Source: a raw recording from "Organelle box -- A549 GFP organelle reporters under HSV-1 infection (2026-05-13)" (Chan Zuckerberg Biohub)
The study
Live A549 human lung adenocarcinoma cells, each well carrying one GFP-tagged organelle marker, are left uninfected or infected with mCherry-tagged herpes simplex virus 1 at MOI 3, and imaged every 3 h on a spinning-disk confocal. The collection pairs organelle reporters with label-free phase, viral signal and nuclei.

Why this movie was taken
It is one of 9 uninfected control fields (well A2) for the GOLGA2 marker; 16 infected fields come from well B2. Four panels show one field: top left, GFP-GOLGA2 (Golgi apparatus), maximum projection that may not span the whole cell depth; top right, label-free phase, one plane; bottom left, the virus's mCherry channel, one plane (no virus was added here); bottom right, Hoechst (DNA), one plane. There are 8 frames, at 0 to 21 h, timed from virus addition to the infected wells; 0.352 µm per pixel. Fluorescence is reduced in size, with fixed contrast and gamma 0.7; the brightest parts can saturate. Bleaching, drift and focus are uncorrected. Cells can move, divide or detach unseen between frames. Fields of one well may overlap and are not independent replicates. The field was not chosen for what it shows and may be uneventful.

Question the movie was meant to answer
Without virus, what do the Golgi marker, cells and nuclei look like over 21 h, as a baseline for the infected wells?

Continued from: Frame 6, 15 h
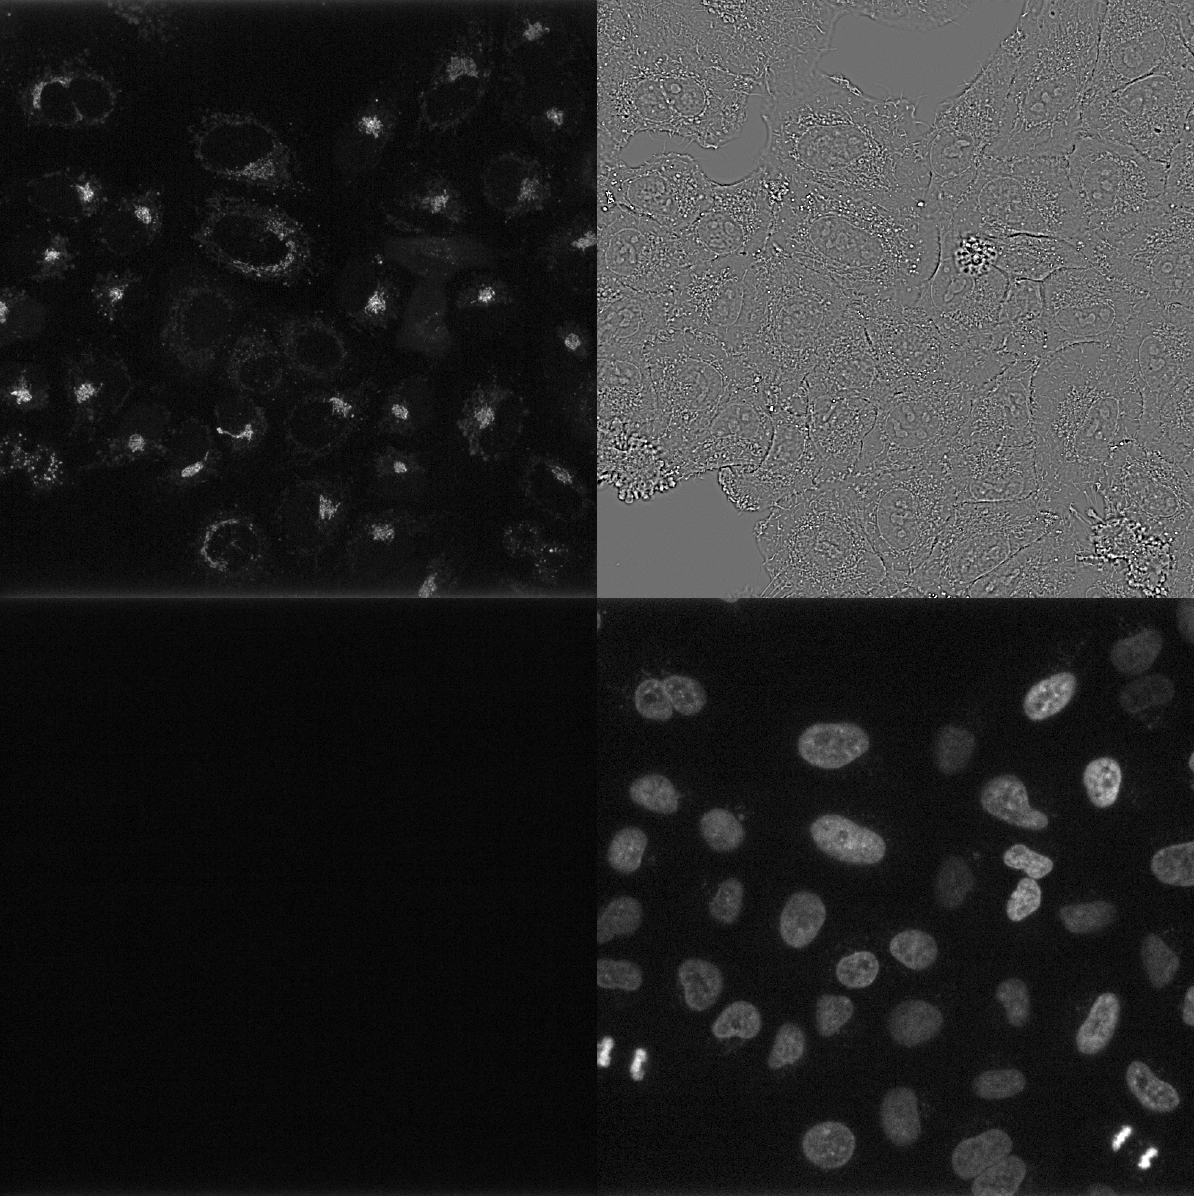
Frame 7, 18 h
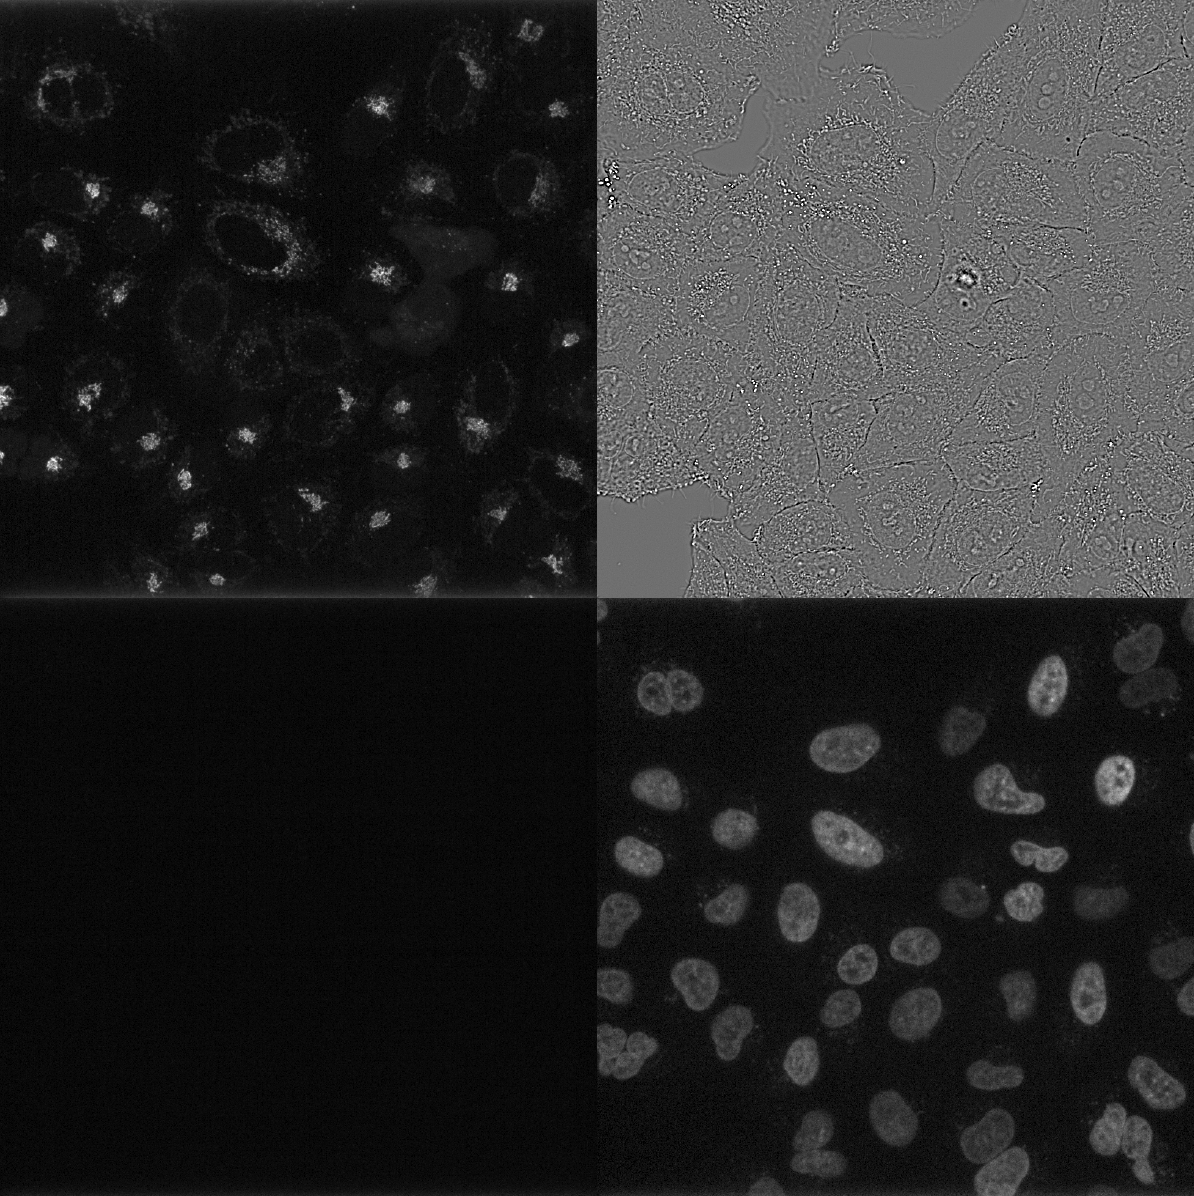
Both cells caught in telophase at 15 h have returned to interphase: their chromatin has decondensed into close-set, lobed nuclei, and their scattered GOLGA2 puncta have gathered into one compact Golgi per daughter, again on outward sides, though one lower-left daughter is cut by the field edge. Phase shows them flattened, with blisters and retraction fibres gone, which confirms mitotic blebbing, and the lower-left gap has shrunk by about 40% as cells respread. Whether cytokinesis is complete is unclear where sister nuclei touch.

Near the bottom, the cell with a ring-like ribbon has divided unseen, leaving two smaller nuclei with separate Golgis. The large central cells remain undivided, the lower with an extended ribbon and the upper with a one-sided patch. Two bar-shaped Golgis in probable daughters have become compact, perhaps as post-mitotic ribbon assembly finished.

The central daughters remain diffuse for GFP, as their mother was before dividing, so incomplete Golgi reassembly is an unlikely explanation; mislocalised reporter remains likelier. The dying remnant has shrunk to a small refractile body over a neighbour, possibly being engulfed. No mitotic figure is visible now.

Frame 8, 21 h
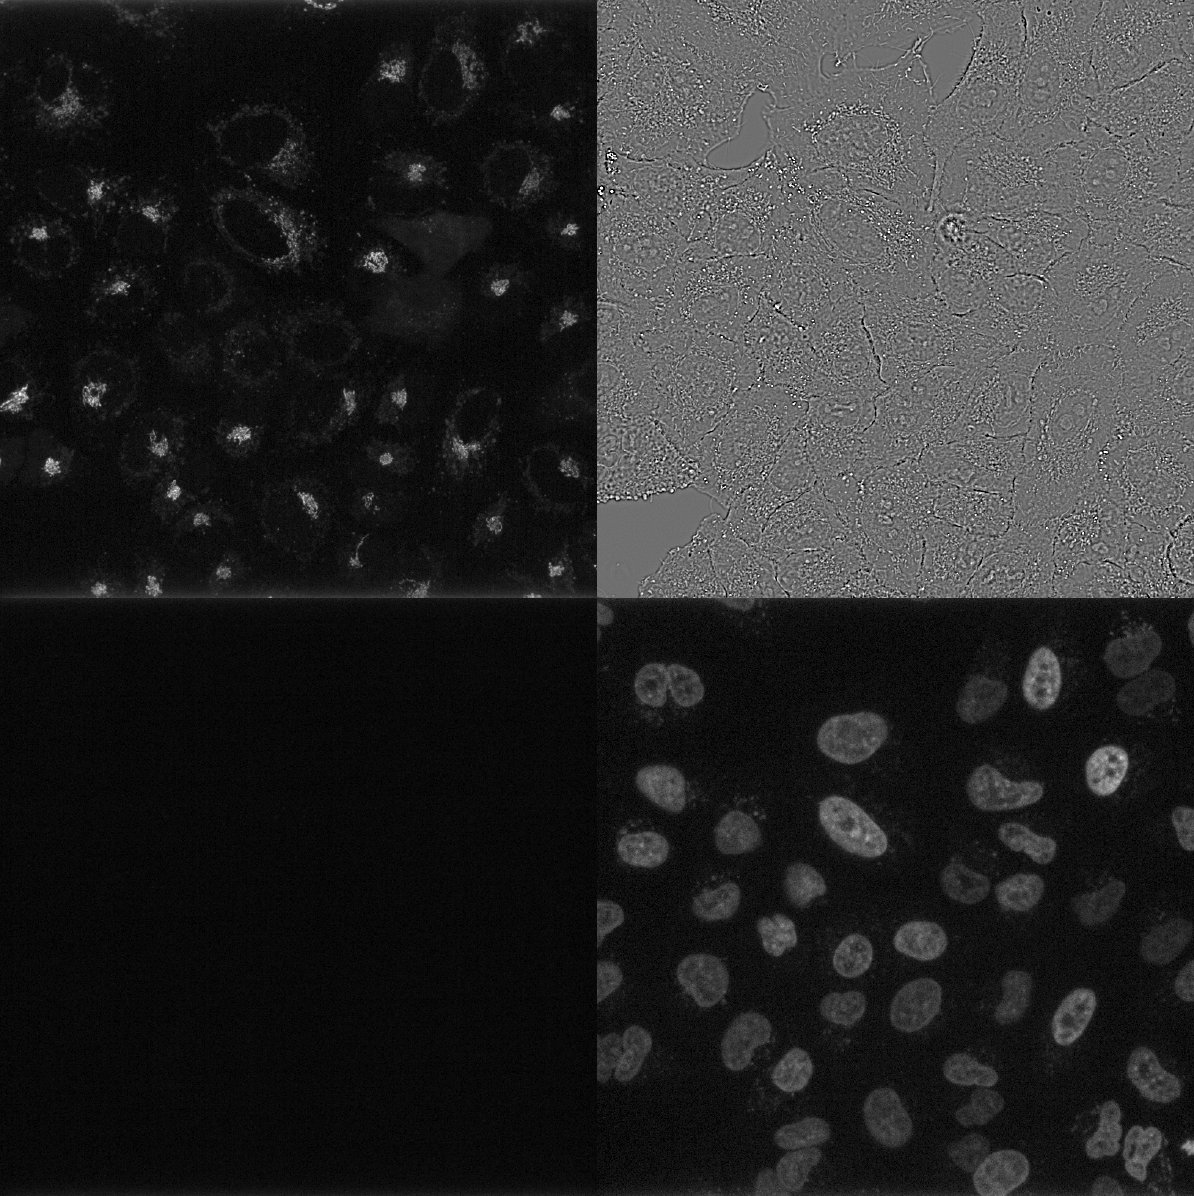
Proliferation continues to the end of this uninfected baseline. Two more cells divided unseen: the low-GOLGA2 cell left of centre now appears as two smaller nuclei, one lobed, and near the bottom another has given two nuclei, one beside a compact Golgi and the other beside a thin, drawn-out ribbon. A rounded cell cut by the lower-right border holds very bright, condensed Hoechst signal, probably mitotic. The lower-right sister nuclei have moved apart, making completed cytokinesis there likely.

In the upper-left cell, GOLGA2 has gathered from around both nuclear bodies to one side, beneath their cleft, further supporting one shared cell and showing that a ring-like Golgi can regather without division. Both large central cells remain undivided; the lower one's ribbon has drawn in toward one side, as the upper one's already had. Cells have spread farther, leaving about 3% of the field bare.

The dying remnant is still refractile and now lies at a cell border, so engulfment remains unproven. Faint extranuclear Hoechst specks are more visible, perhaps dye in lysosomes. With mCherry still dark, Golgi extension, opening and regathering occur here without virus.

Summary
These uninfected A549 cells kept growing, spreading and dividing. In interphase, GOLGA2 mostly marked one compact Golgi beside the nucleus, as expected from dynein-driven gathering near the centrosome; some cells kept looser ribbons or patches. From 0 to 21 h about 13 cells divided, roughly eight of them unseen between frames. Where mitosis was caught (3, 9 and 15 h), chromatin was condensed and GOLGA2 scattered. By the next frame most daughters held rounded, flattened or lobed nuclei with one compact Golgi each, often on the side away from the sister, so reassembly took at most about 3 h. In other work, CDK1 phosphorylation of GM130 favours importin-α binding that displaces p115 and promotes disassembly (PMC6754406); the movie shows the outcome, not the kinase. Division and spreading cut bare area from about 27% to 3% of the field. One blebbed body without a nucleus, present from 0 h, became refractile and probably was a dying cell's remnant.

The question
Partly answered. Without virus, cells stayed attached and kept compact or extended Golgis (0–21 h), and mCherry stayed dark. Nuclei were oval, notched, lobed or paired, so odd nuclear shape alone is not damage. Scattered GOLGA2 in living cells appeared only around mitosis (3, 9, 15 h) and regathered (6, 12, 18 h). In an infected field, by contrast, many interphase cells held separate GOLGA2 puncta by 12 h and still did at 21 h. Lasting interphase dispersal is thus the more telling sign, but not proof in a single cell: in another control field, one uninfected cell kept a loose, scattered Golgi over its nucleus for most of the 21 h. Controls should be time-matched because crowding rises. The limits are few fields, 3 h gaps, single-plane nuclei, uneven reporter expression and Hoechst dimming that may be bleaching or focus.

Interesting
1. Golgi opening may precede division. In eleven cells with a measurable Golgi, its radius in the last frame before division or visible mitosis had a median near 4 µm, against 2.4 µm in other cells. Among other cells with similarly large nuclei it was about 3 µm, and that difference was not clear. This could be G2 unlinking (PMC10941482) or simply larger cells. Open ribbons also persisted or regathered without division. Confidence is low to moderate. Test: image every 10 min with a FUCCI or PCNA reporter.

2. The two large central cells, with nuclei of roughly 360–450 µm² against about 220 µm² typically, did not divide in 21 h. The lower kept an extended ribbon; the upper's gathered to one side from 6 h. They may be polyploid, arrested or slow-cycling. The persistence is clear; the cause is a guess. Test: measure integrated DNA content in z-stacks, EdU uptake, p21 and centrosome number.

3. One low-GOLGA2 cell gained diffuse GFP between 6 and 12 h, before it divided, and its daughters stayed diffuse through 21 h. Cells like this also exist in another uninfected field from 0 h. The reporter may be cleaved or mislocalised, or the Golgi itself altered. Inheritance is fairly sure, the mechanism unknown. Test: stain endogenous GM130 and giantin in these cells, and blot sorted diffuse cells for free GFP.

